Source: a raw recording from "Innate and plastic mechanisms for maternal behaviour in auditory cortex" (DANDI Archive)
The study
The authors image calcium in excitatory or inhibitory neurons of the auditory cortex of female mice while playing pure tones, recorded pup distress calls, or calls morphed in tempo. They ask how much of the cortex's sensitivity to pup calls is innate, and how experience with pups and oxytocin shape it.

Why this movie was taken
It is one of many recordings collected to compare sound responses between animals with different pup experience; it was not chosen for what it shows and may be uneventful. It shows the right auditory cortex in vivo of mouse EV84 (C57BL/6), a virgin female co-housed with a mother and litter. Two-photon imaging, one grey panel: a calcium indicator (type not recorded) in excitatory neurons; a cell brightens as calcium rises with firing. Prototypical calls (the most common interval between syllables) and non-prototypical calls were played; the session name suggests calls j1a (non-prototypical), j6b and j5b. Sound times are not stored, so changes cannot be tied to a call. The clip is raw frames 402-635 of 1220, about 0.26 s per frame, 59.14 s in all. Running mean of 3 frames (0.8 s), light smoothing, fixed contrast (gamma 0.7); no motion or bleaching correction. Scale not recorded; the picture may be rotated or mirrored.

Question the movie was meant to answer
Do excitatory neurons change in brightness while prototypical and non-prototypical pup calls are played, and which cells, when and how often?

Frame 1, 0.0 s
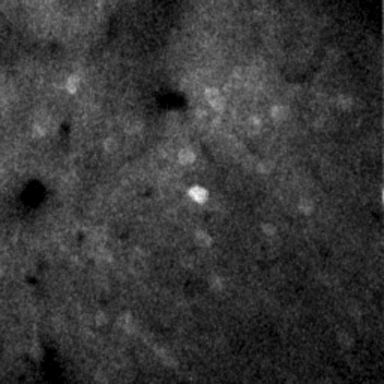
The excitatory neurons of this mouse's right auditory cortex sit in a felt of dendrites and axons, the neuropil, whose pooled indicator signal makes the diffuse haze between cell bodies. When such a neuron spikes, voltage-gated channels let calcium in; the indicator brightens within a fraction of a second and typically fades over a second or so as calcium is pumped out. Blood vessels carry no indicator, so the sharp dark ovals are probably vessels crossing the plane, and the broader dark areas are probably shadows of vessels above.

The recording probes which of these neurons fire to pup calls at typical or atypical tempo. In other work, responses to pup calls in the left auditory cortex of virgins grow while they live with a mother and litter, and oxytocin promotes this plasticity (PMC8387235); this recording is from the right side.

At this moment most visible somata are only slightly brighter than the neuropil, as expected of neurons firing little or not at all. One soma near the centre stands far above the rest and looks filled, without a dark nucleus. It may be firing, but a cell overloaded with indicator, or an unhealthy one with indicator in its nucleus and chronically high calcium, would look the same. Only a later rise or fall can separate these. A moderately bright, round neighbour and a small group near the upper vessel are the other cells to follow.

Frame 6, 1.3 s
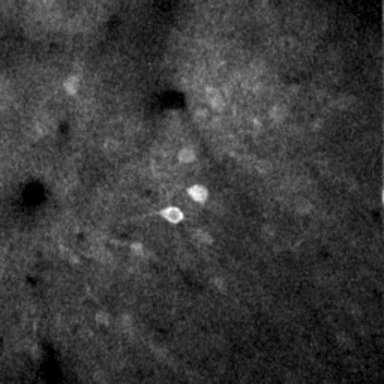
A previously silent neuron has probably fired a burst of spikes. Just beside the steady bright cell, a soma indistinguishable from neuropil at 0.5 s appears by 0.8 s and by 1.3 s rivals its neighbour. Its bright rim around a darker nucleus fits a healthy cell with indicator kept in the cytoplasm. The process tapering from one pole, probably a proximal dendrite, lights up too, as expected if spikes travel back into it and open calcium channels there. The averaging spreads a sudden jump over three frames, so the true onset may be sharper.

A smaller soma farther along that side, with a short process, brightens more weakly at nearly the same time, perhaps through shared input, evoked or spontaneous. Several faint somata elsewhere dim, so a slight focus shift may contribute, but it would hardly explain so large a rise beside an unmoved cell.

The filled cell barely changes, which favours chronically high signal over a brief burst.

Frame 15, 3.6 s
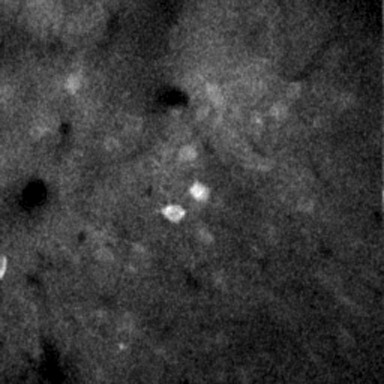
The ring-shaped neuron keeps its calcium high: its soma stays bright for more than two seconds after its onset, dimming only modestly. This suggests continued firing or repeated bursts, although a slowly decaying indicator could stretch the signal. Its thin process fades by about 2.8 s. A thin dendrite can clear calcium faster than a soma, but here the nucleus also looks less dark and fine vessels have sharpened elsewhere, so a focus shift probably contributes.

The smaller soma behaves more transiently: with its process, it stays lit until about 2.0 s, then sinks toward neuropil by 3.6 s. A compact spot next to it appears at 1.5 s, peaks near 2.0 s and fades alongside it.

Another neuron, cut by the field edge, emerges at 2.6 s and is bright by 2.8 s with a crescent rim. The sideways drift seems too small to have brought it in, so it probably began firing later, which argues against one synchronous volley.

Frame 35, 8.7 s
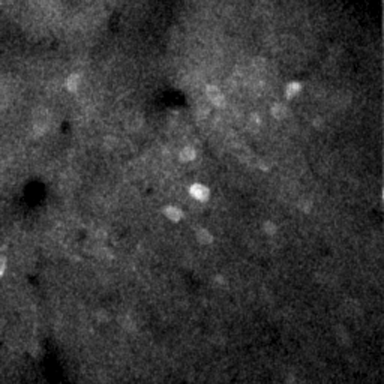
The ring-shaped neuron probably fires again and then falls quiet. After sagging slightly by 4.4 s, its soma brightens at 5.4 s, with the dark nucleus and thin process visible again, then dims steadily to only modestly above neuropil by 8.7 s. A second rise favours repeated bursts over one slowly decaying transient, and the long fall looks like calcium clearance plus indicator decay once firing drops. The filled neighbour stays nearly constant, so focus alone is unlikely to explain it. It is not alone: the neuron cut by the field edge rises a second time, peaking near 5.1 s, and a thin curved process beside the upper vessel lights faintly for about a second around 5 s. Shared input could link the three.

A different neuron, beyond the group near the upper vessel, takes its turn: barely above neuropil at 3.6 s, clearly lit by 4.4 s, brightest around 6.1–6.9 s, and fading but still bright at 8.7 s. That slow climb suggests spikes adding up over a second or two. Partly staggered, partly coincident activity could reflect different preferences within the calls or spontaneous firing.

A faint round soma emerging from about 6.9 s is too weak to separate from a focus change.

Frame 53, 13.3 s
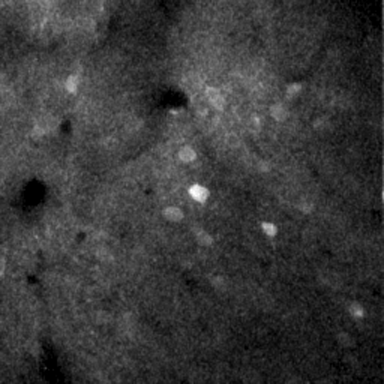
Two excitatory neurons raise their calcium almost together, probably by firing bursts, and a third follows. A soma across from the ring-shaped neuron, on the far side of the filled cell, is faint at 8.7 s, begins to brighten with a short process at 9.5 s, and is intense by 10.2 s. It holds until about 11.8 s and is still clearly lit at 13.3 s, suggesting a stronger or longer burst.

The ring-shaped neuron also rises again between 9.5 and 10.2 s, its process reappearing, then sinks close to neuropil by 13.3 s, so its quiet was only a pause. Its three rises, near 1, 5.4 and 10.2 s, are roughly evenly spaced; repeated sounds could pace that, but three events without sound times cannot exclude spontaneous bursting.

Farther out, another soma appears only at 11.0 s and then fades, so activity remains staggered. The neuron beyond the vessel group keeps clearing calcium, while the filled cell stays steady, arguing against a focus shift as the main cause.

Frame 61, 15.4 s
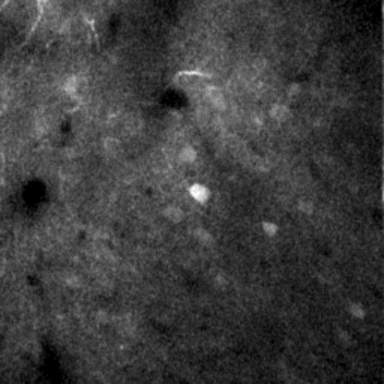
Calcium probably now rises in dendrites rather than cell bodies. Beside the upper vessel, a thin curved process with no soma attached in this plane emerges faintly at 14.3 s, is clear by 14.6 s and bright by 15.1 s. Branched processes near the upper edge, and a fainter one beside a soma nearer the left-hand vessels, appear only between 14.6 and 15.1 s. Such segments could be branches of neurons whose somata lie outside the plane, lit by back-propagating spikes or by local dendritic spikes, in which NMDA receptors and calcium channels admit calcium; the movie cannot separate these.

A focus shift must be taken seriously: the round neighbour and other somata soften as these branches sharpen, and vessel outlines change slightly. It could have brought lit dendrites into view, though the staggered onset leaves room for true activity.

Several somata lit at 13.3 s also dim, fitting calcium clearance plus that shift. The filled cell stays bright.

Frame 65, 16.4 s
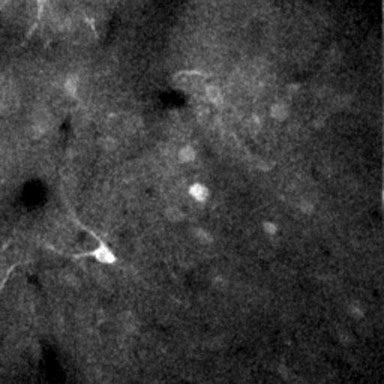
A previously silent excitatory neuron below the left-hand vessel fires what is probably a strong burst, flooding its soma and dendrites with calcium. Its soma is barely visible at 15.6 s, a bright rim around a darker centre at 15.9 s, and almost uniformly bright by 16.4 s, still rising. That outlasts the three-frame averaging, so several spikes probably add up. Two dendrites diverging around a small, probably capillary, gap become clear by 16.1 s and brighten with the soma, consistent with back-propagating spikes, though this frame rate cannot show which compartment led. A separate process at the field edge lights up almost together with them and may be another branch or another active cell.

The capillary gap stays put, so a focus shift cannot easily explain this rise. Some refocusing does occur: somata near the upper vessel sharpen as the curved dendrite dims, which strengthens the earlier caution about that dendrite, though calcium clearance could contribute.

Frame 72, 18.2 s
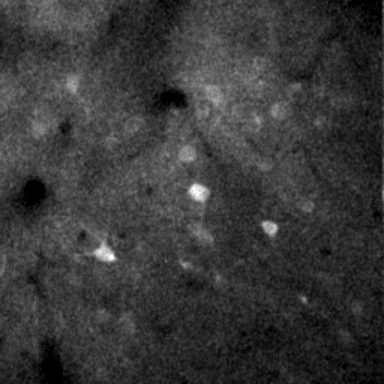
The bursting neuron below the left-hand vessel has probably stopped firing strongly and is clearing its calcium. Its soma and both dendrites stay bright to about 16.9 s. By 17.4 s the distal dendrites are fading, and by 18.2 s only their stumps remain beside a still-bright soma. Thin dendrites have more membrane for pumps and exchangers per volume, so they can clear calcium faster than a cell body. In other cortical pyramidal cells, GCaMP6s transients likewise decay more slowly in the soma than in dendrites (PMC6974354). The field-edge process rises and falls with this neuron's own dendrites. By contrast, the upper-edge branches and the curved dendrite by the vessel have been dimming gradually since about 15.6 s, before this burst peaked. Each group of dendrites therefore declines after its own peak, which fits clearance better than one common loss of focus, although small focus changes may add to it.

As that neuron declines, a compact soma on the far side of the filled cell, steady until 17.4 s, brightens from 17.7 s and is clearly higher by 18.2 s. Refocusing may sharpen it, but the filled cell changes much less, so a modest new burst is likely. Two small spots emerging near 17.4–18.2 s could be dendrite fragments newly in plane.

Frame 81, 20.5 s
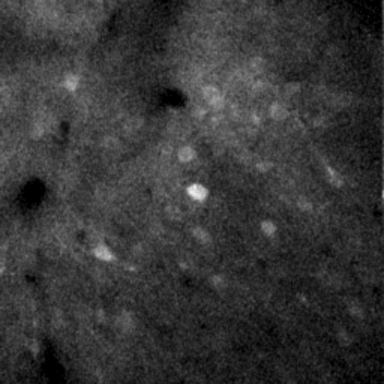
Calcium clearance dominates in the neurons that were recently active. The neuron below the left-hand vessel loses its remaining dendritic stumps by about 19.5 s, while its soma dims gradually and is still well above neuropil at 20.5 s, some four seconds after its burst. That is slower than the second or so I first gave as typical, so a large calcium load, a slow indicator or some continued firing is likely. A thin process appears at its opposite pole from 19.5 s as the soma dims, which suggests a dendrite tilting into focus more than new spiking.

The compact soma beyond the filled cell also fades, mostly after 18.9 s, fitting a short burst, and the two small spots sink with it.

Near the field edge beyond that soma, a spindle-shaped structure emerges faintly at 19.5 s and is clearly lit, with a tapering process, by 20.5 s. It is probably an obliquely cut neuron or thick dendrite becoming active, though refocusing could contribute. The filled cell remains steady.

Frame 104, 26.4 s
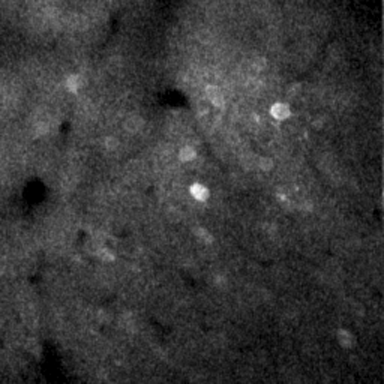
The local population spends about five seconds mostly quiet, then one excitatory neuron fires what is probably a strong burst. This round soma beyond the group near the upper vessel, a nearer neighbour of the one active around 6 s and silent until now, stays faint through 25.3 s, then by 26.4 s has a bright rim around a less bright nucleus. It was already in plane, and the filled cell is unchanged, so calcium entry explains the jump better than refocusing. Short processes and spots around it may be its dendrites. Farther off, two small puncta light up, perhaps dendrite cross-sections, and a soma in the far corner brightens more weakly. Their near-coincidence suggests shared input, but sounds are untimed.

Before this, the neuron below the left-hand vessel brightens again slightly at 21.5–21.8 s, its dendrites reappearing while the filled cell and round neighbour hold steady. A few added spikes are likely; it then fades to little above neuropil by 25.3 s. The compact soma and the spindle-shaped structure fade too. A thin process near the lower edge shows only around 21.8–23.6 s, with no soma in plane. The curved dendrite beside the upper vessel lights again, briefly, near 24.8 s, this time without the upper-edge branches that joined it at 15 s, so a common focus shift is a weaker explanation here.

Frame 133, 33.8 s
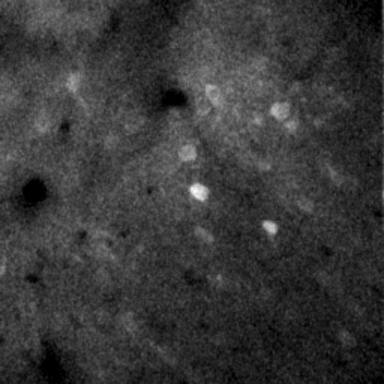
Three excitatory cells peak almost together, then others take turns. The round soma beyond the vessel group is brightest at 26.9 s, the far-corner soma at 27.1 s, and the puncta seen at 26.4 s merge into a bright wedge, perhaps an obliquely cut cell or dendrite, also peaking at 27.1 s. Onsets within about a quarter of a second suggest shared input, evoked or spontaneous. All three then clear calcium over one to three seconds.

A smaller soma touching the round one lights up by about 30.7–31.2 s with a long, forked dendrite, probably from back-propagating spikes. Most of the dendrite is gone by 32.5 s while the soma fades more gradually. The round soma, nearly back to baseline, rises again by about half between 31 and 32 s, so it probably fires a second, smaller burst.

The strongest late response is the compact soma on the far side of the filled cell, at the same position as the one active near 10 and 18 s. Still dim at 31.2 s, it is intense, with a short process, by 32.5 s and slightly dimmer at 33.8 s. Three cells thus become active within about a second and a half. With the filled cell steady, bursts are the likeliest cause, although other thin processes come and go around then and refocusing may contribute.

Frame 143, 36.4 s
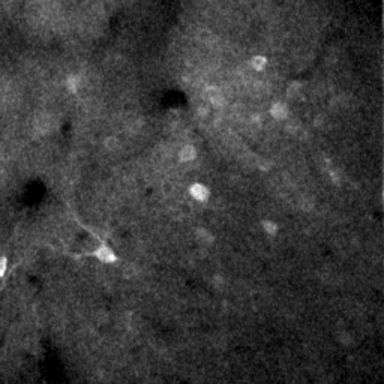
The neuron below the left-hand vessel probably fires another burst, some 20 s after its first strong one. Its soma barely stands out at 35.1 s, is faintly raised by 35.6 s, and is intense by 36.4 s, though its peak is clearly lower than before. The same two dendrites light up around the capillary gap, so calcium again reaches well beyond the soma. The repeat shows that the cell can still drive its dendrites, though without sound times it cannot be called a response to a call.

The neuron cut by the nearby field edge, active in the first seconds, jumps first, between 33.8 and 34.3 s, and stays bright. Its lead of over a second marks it as a separate cell. The curved process beside it lights only at 36.1–36.6 s, together with the left-hand neuron's dendrites, as it did at 16 s when the edge soma was dark. That process therefore probably belongs to the left-hand neuron, or to a cell firing with it, rather than to the edge neuron.

The spindle-shaped structure near the opposite field edge lights a second time, peaking near 35.1 s. Beyond the vessel group, another soma appears between 35.8 and 36.4 s with a bright rim and dark nucleus, probably a fresh burst. The compact soma beyond the steady filled cell meanwhile clears its calcium over about two seconds.

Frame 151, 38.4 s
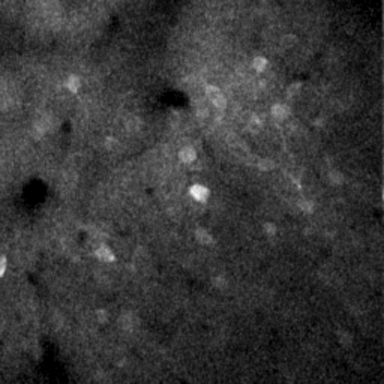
The neuron below the left-hand vessel has probably ended its second strong burst and is clearing calcium. Both dendrites are still lit at 36.6 s but almost gone by 37.1 s, while the soma dims gradually and stays above neuropil at 38.4 s. That order and pace repeat its first burst, when the dendrites also faded within under a second. The process near the field edge fades together with these dendrites, as expected if it is another branch. The distant spindle-shaped structure instead declines slowly, over more than three seconds, so the quick dendritic loss is not a loss of signal everywhere. Two faint somata do emerge below, so a small focus shift may still contribute.

The edge neuron brightens once more near 37 s, then loses more than half of its signal by 38.4 s, which suggests a further short burst followed by clearance.

The newly active soma beyond the vessel group also fades slowly, and its dark nucleus becomes less distinct.

By 38.1 s a thin, beaded process, probably a dendrite, appears beside the round soma, running toward a faint cell body. Without a clear somatic burst, refocusing explains it as well as calcium entry. The filled cell stays steady.

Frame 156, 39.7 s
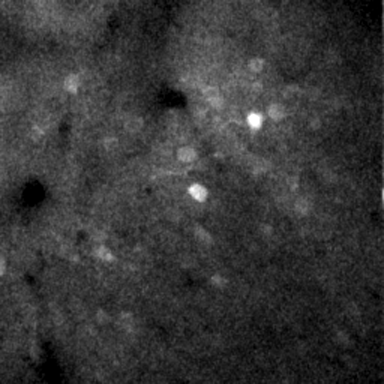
One small excitatory neuron beside the round soma beyond the vessel group fires what is probably a strong burst, its first here. Only a faint spot at 38.4 s, it brightens at 38.7 s, outshines the filled cell by about 39.2 s and is a uniformly bright soma by 39.4–39.7 s, where the display saturates and hides any further rise, so its burst cannot be ranked against earlier saturating ones. It lies on the opposite side of the round soma from the cell that lit its forked dendrite near 31 s, so it is a different neuron. A thin process toward the upper vessel appears with the soma, consistent with back-propagating spikes.

The signal starts as a spot and widens to fill the soma, so the plane may also be moving toward the cell's middle: the beaded process vanishes by 39.2 s and another process emerges between the filled cell and its round neighbour. The filled cell is nearly unchanged, so calcium entry must supply most of the rise.

The field-edge neuron and the one below the left-hand vessel keep dimming, probably clearing calcium, though slight drift also moves the edge cell out of view.

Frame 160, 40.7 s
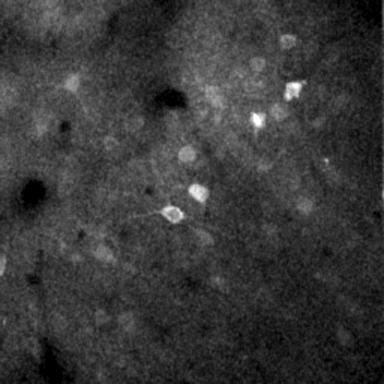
Two excitatory neurons probably burst almost together, with a third joining more weakly. The neuron beside the filled cell, at the position of the ring-shaped one active early on, is faint at 40.2 s. By 40.7 s it has a sharp bright rim, a darker nucleus and a thin process lit well away from the soma. Beyond the vessel group, the neuron that was active near 6 s and then quiet for over twenty seconds is barely visible at 39.9 s, then becomes intense with short stubs, probably dendrite bases, while a soma farther out rises modestly. All three reach half of this climb within one frame of each other, near 40.4 s; sharp onsets could be stretched by averaging. The coincidence suggests shared input, from sound or spontaneous network activity. The ring-shaped neuron stayed near baseline from about 16 to 40 s, which argues against regular pacing.

The saturated neuron shrinks to a bright core within a dimmer soma, and its process toward the vessel gives way to one on another side. Some clearance is likely, but the plane has probably shifted too, perhaps sharpening the new cells. The filled cell stays steady.

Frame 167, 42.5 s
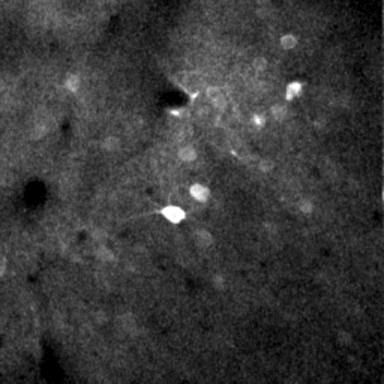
The ring-shaped neuron probably fires a second, much stronger burst on top of its first. Its rim stays bright around a darker nucleus until about 41.5 s; by 42.0 s the whole soma saturates the display, and it stays saturated at 42.5 s. The lost nuclear gap need not mean nuclear calcium, since clipping and glow from cytoplasm above and below the nucleus would hide it. Two more thin dendrites light up with the soma, as back-propagating spikes would produce, and the steady filled cell beside it argues against refocusing as the main cause.

Processes hugging the upper vessel also brighten, one spot from about 42.0 s and a forked process by 42.5 s. The spot goes from near neuropil to as bright as the filled cell within about half a second while the filled cell and round neighbour hold steady, so calcium entry must supply most of it. The thin curved dendrite that lit near 15 s is a separate segment just above the fork and brightens only faintly now. A short process beyond the round neighbour appears too.

The formerly saturated neuron keeps clearing calcium, while the soma beyond it, still climbing to about 42.2 s, holds its signal longer.

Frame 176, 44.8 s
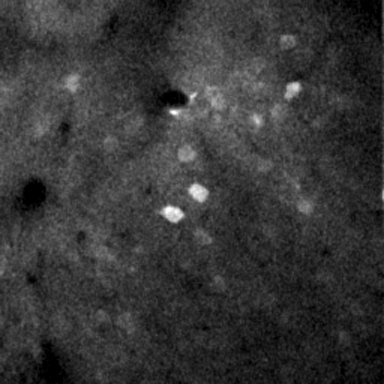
The ring-shaped neuron has probably stopped firing strongly and is clearing its calcium. Its long dendrites shorten by 43.0 s and are almost gone by 43.5 s, while the soma stays near saturation until about then and dims only partly by 44.8 s. This is the soma-after-dendrite order seen before, though clipping hides when the somatic decline began. Its nucleus is still not distinct as saturation eases, so some nuclear signal or glow from outside the plane remains possible.

Calcium in the processes hugging the upper vessel probably peaks later. The forked process and the spot across the vessel are strongest around 43.0–43.5 s, with small spots toward the round neighbour, and then recede unevenly. Their shared timing suggests related branches of one cell. They are still well lit at 44.8 s, whereas thin dendrites elsewhere fade within about a second. They may therefore be thick proximal branches, or a soma edge pressed against the vessel. The dark vessel profile narrows mainly on the side where they glow, so it says little about a change of plane.

A thin process near 44.0 s fades without a somatic burst. Beyond the vessel group, two recently active somata brighten again together near 43.8 s, the outer one to its highest level so far, then dim. A further joint burst is likely, though the round neighbour brightens slightly too, so focus may contribute; the filled cell is steady.

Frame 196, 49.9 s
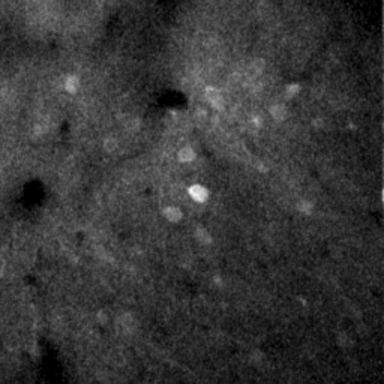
Calcium clearance dominates this interval, with no clear new somatic burst. The ring-shaped neuron dims from near saturation to moderately above neuropil by 49.9 s, so strong firing has probably stopped. Its decline lasts over five seconds, fitting a large calcium load removed by pumps and exchangers, plus slow indicator unbinding. The decline pauses near 46.3–46.8 s, when both recently active somata beyond the vessel group brighten a little. The normally steady filled cell brightens by a similar amount then, so a small focus change explains this pause better than shared firing. Apart from that, the soma beyond the vessel group fades gradually while the filled cell keeps its level, so a general loss of signal is not the cause.

The ring-shaped neuron's dark nucleus does not clearly return even though clipping has ended. The same filling-in followed its first burst, when nothing was saturated across the soma, so clipping alone cannot explain it. In cultured hippocampal neurons calcium passes freely into the nucleus (PMC1950097), so some indicator inside the nucleus could report it; a changed plane or out-of-focus cytoplasm remains possible.

The process beside the upper vessel is gone by 47.4 s, and the spot below it is nearly gone by 49.2 s, most plausibly by calcium clearance. A small spot below the filled cell, at the site of one lit near 18 s, brightens at 47.1–47.4 s, and a thin process shows near 48.1 s. Without a somatic burst, both remain ambiguous.

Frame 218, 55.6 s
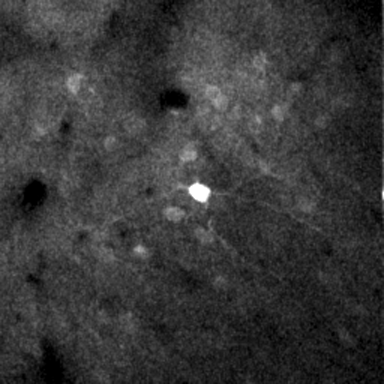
The filled cell finally fires what is probably a strong burst. Steady through 54.5 s, by 55.6 s its soma saturates the display, with short dendrites at opposite poles. Longer thin segments farther away appear together and point roughly back to it, as expected if back-propagating spikes carried calcium entry outward, though their connections are incomplete. The round neighbour barely changes, so refocusing cannot explain the jump. This corrects my early leaning toward a chronically loaded, possibly unhealthy cell: its baseline is high, perhaps from heavy indicator expression, but it can still fire and admit much more calcium. A neuron cut by the field edge on the far side starts to brighten at almost the same time, from about 55.1 s, and is still rising.

Before this, the neighbour that is probably the ring-shaped neuron bursts again, peaking near 52.5 s with its rim brighter than its centre, and clears most of that calcium by 55.6 s. A faint soma near the left-hand vessels lights briefly with it. The small soma farther out, the one that joined the ring-shaped neuron near 1.5 s, then rises by 53.8 s with a long thin process pointing toward it, is strongest around 54.3 s, and fades as the filled cell fires. Recruitment is thus mostly sequential, with two near-coincidences, though whether calls drive it remains unknown.

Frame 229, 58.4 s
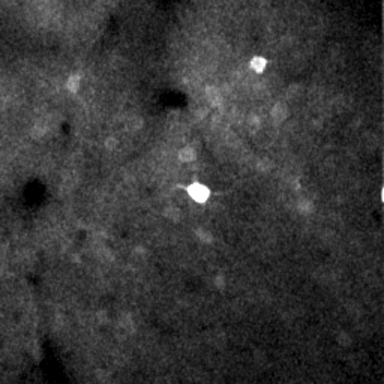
The filled cell probably keeps firing for about another second, driving calcium through much of its dendritic tree, after which the dendrites clear it. Its dendrites brighten from 55.6 s to a peak near 56.6 s, when branches on both sides visibly join the soma. That settles the incomplete connections I noted before and makes back-propagating spikes more likely. Distal branches fade by 57.3 s and only proximal stubs remain at 58.4 s, while the soma stays saturated over an undiminished area, so no somatic decline can be seen yet. The round neighbour changes little during the dendritic peak, arguing against refocusing as the main cause, though slight vessel changes leave it a part in the later loss. The neuron at the far field edge saturates by about 56 s and stays bright, so it was recruited nearly together with the filled cell.

Beyond the vessel group, the neuron that burst near 36 s probably bursts again: faint at 57.3 s, it has a bright rim around a dark nucleus at 57.9 s and is brighter at 58.4 s. The ring-shaped neuron and the small soma farther out sink toward neuropil, so activity again passes from cell to cell, with no call timing to explain the order.

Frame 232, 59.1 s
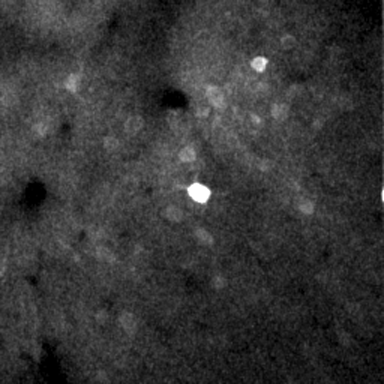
No new burst appears in these last frames; the two recently active excitatory neurons are clearing calcium. The neuron beyond the vessel group seems to have peaked near 58.4 s. It dims steadily to 59.1 s but stays far above neuropil, its rim still brighter than its nucleus, which fits a short burst followed by slow clearance. The filled cell loses the remaining signal in its proximal dendrites, with one stub nearly gone and the other faint, while its soma stays saturated. That extends the dendrite-before-soma order, although the clipped soma still hides its own decline.

Several quiet somata, including one beside the filled cell and another past the bursting neuron, become slightly clearer as faint discs or rings. Because they emerge together and weakly, a small focus shift explains them better than shared firing, and it may exaggerate the dendritic loss.

Over the minute, sparse neurons fired in staggered, sometimes repeated bursts; without sound times, none can be assigned to a pup call.

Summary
In this mouse's auditory cortex, spikes probably open voltage-gated channels, calcium brightens the indicator, and pumps, exchangers and indicator unbinding restore baseline over seconds. Activity was sparse, mostly staggered, but several cells rose together near 27, 31–32 and 40.4 s. The ring-shaped neuron beside the filled cell rose near 1, 5.4 and 10.2 s, was near baseline from about 16 to 40 s, then burst at 40.7–42.5 s and again near 52.5 s. A compact soma across from it rose near 10, 18 and 32 s. The neuron below the left-hand vessel burst near 16 s and, more weakly, near 36 s with the same two dendrites, with a small extra rise near 21.8 s. A neighbour cut by the field edge was active near 3–5 and 34–37 s. Beyond the upper vessel, one soma fired near 6 and 41 s, another near 27 and 32 s, another near 36 and 58 s, and one only near 39 s. The filled cell stayed steady until 54.5 s, then saturated the display by 55.6 s and filled its dendrites with calcium near 56.6 s, together with a cell at the far field edge. Quieter spells came around 21–25 and 45–50 s. Small focus shifts complicate the dendritic changes.

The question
This movie answers the question partly. Excitatory neurons clearly change in brightness: about seventeen cells, a few of them cut obliquely or by the field edge, rise at least once, and about nine of these rise more than once. The ring-shaped neuron has about five or six rises, the compact soma three, the neuron below the left-hand vessel two strong ones, and the filled cell one strong burst. The clearest evidence is the ring-shaped neuron at 42.5 s beside the steady filled cell, and the filled cell saturated at 59.1 s while its round neighbour is nearly unchanged. The movie cannot show whether any rise followed a call, or whether prototypical and non-prototypical calls differed, because sound times are missing. Spontaneous firing remains possible throughout.

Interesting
1. The filled cell combines a high baseline with a late, strong burst. In another recording of the same field it is also bright throughout, without a comparable burst, so the baseline is a lasting property of the cell. Heavy indicator expression or nuclear indicator in a still-excitable cell could explain this. I am fairly confident it fired, but unsure why its baseline is high. A nuclear counterstain and targeted patch recording would test this.

2. Dendrites lose signal before somata, near 17–18, 37, 43 and 57–59 s. Faster clearance from thin processes is plausible, given their surface-to-volume ratio, and GCaMP6s transients decay more slowly in somata than dendrites of other cortical pyramidal cells (PMC6974354). Different dendrites fade after their own peaks rather than all at once, which favours clearance, but my confidence is moderate because focus shifts recur. Fast volumetric imaging with a calcium-insensitive second marker could separate clearance from movement.

3. One thin curved dendrite beside the upper vessel lights near 5, 15 and 25 s, and faintly near 43 s, each time for a second or two and without a soma in plane. Thicker processes against the same vessel are a separate structure; they light near 43 s and fade over several seconds. The dendrite could carry local dendritic spikes or back-propagating spikes from an unseen cell. In layer 5 visual cortex only 1.4% of apical tuft events lacked a somatic event (PMC6974354), so my confidence in local spikes is low. Simultaneous imaging of dendrite and parent soma would separate these sources, and blocking NMDA receptors would test a local mechanism.

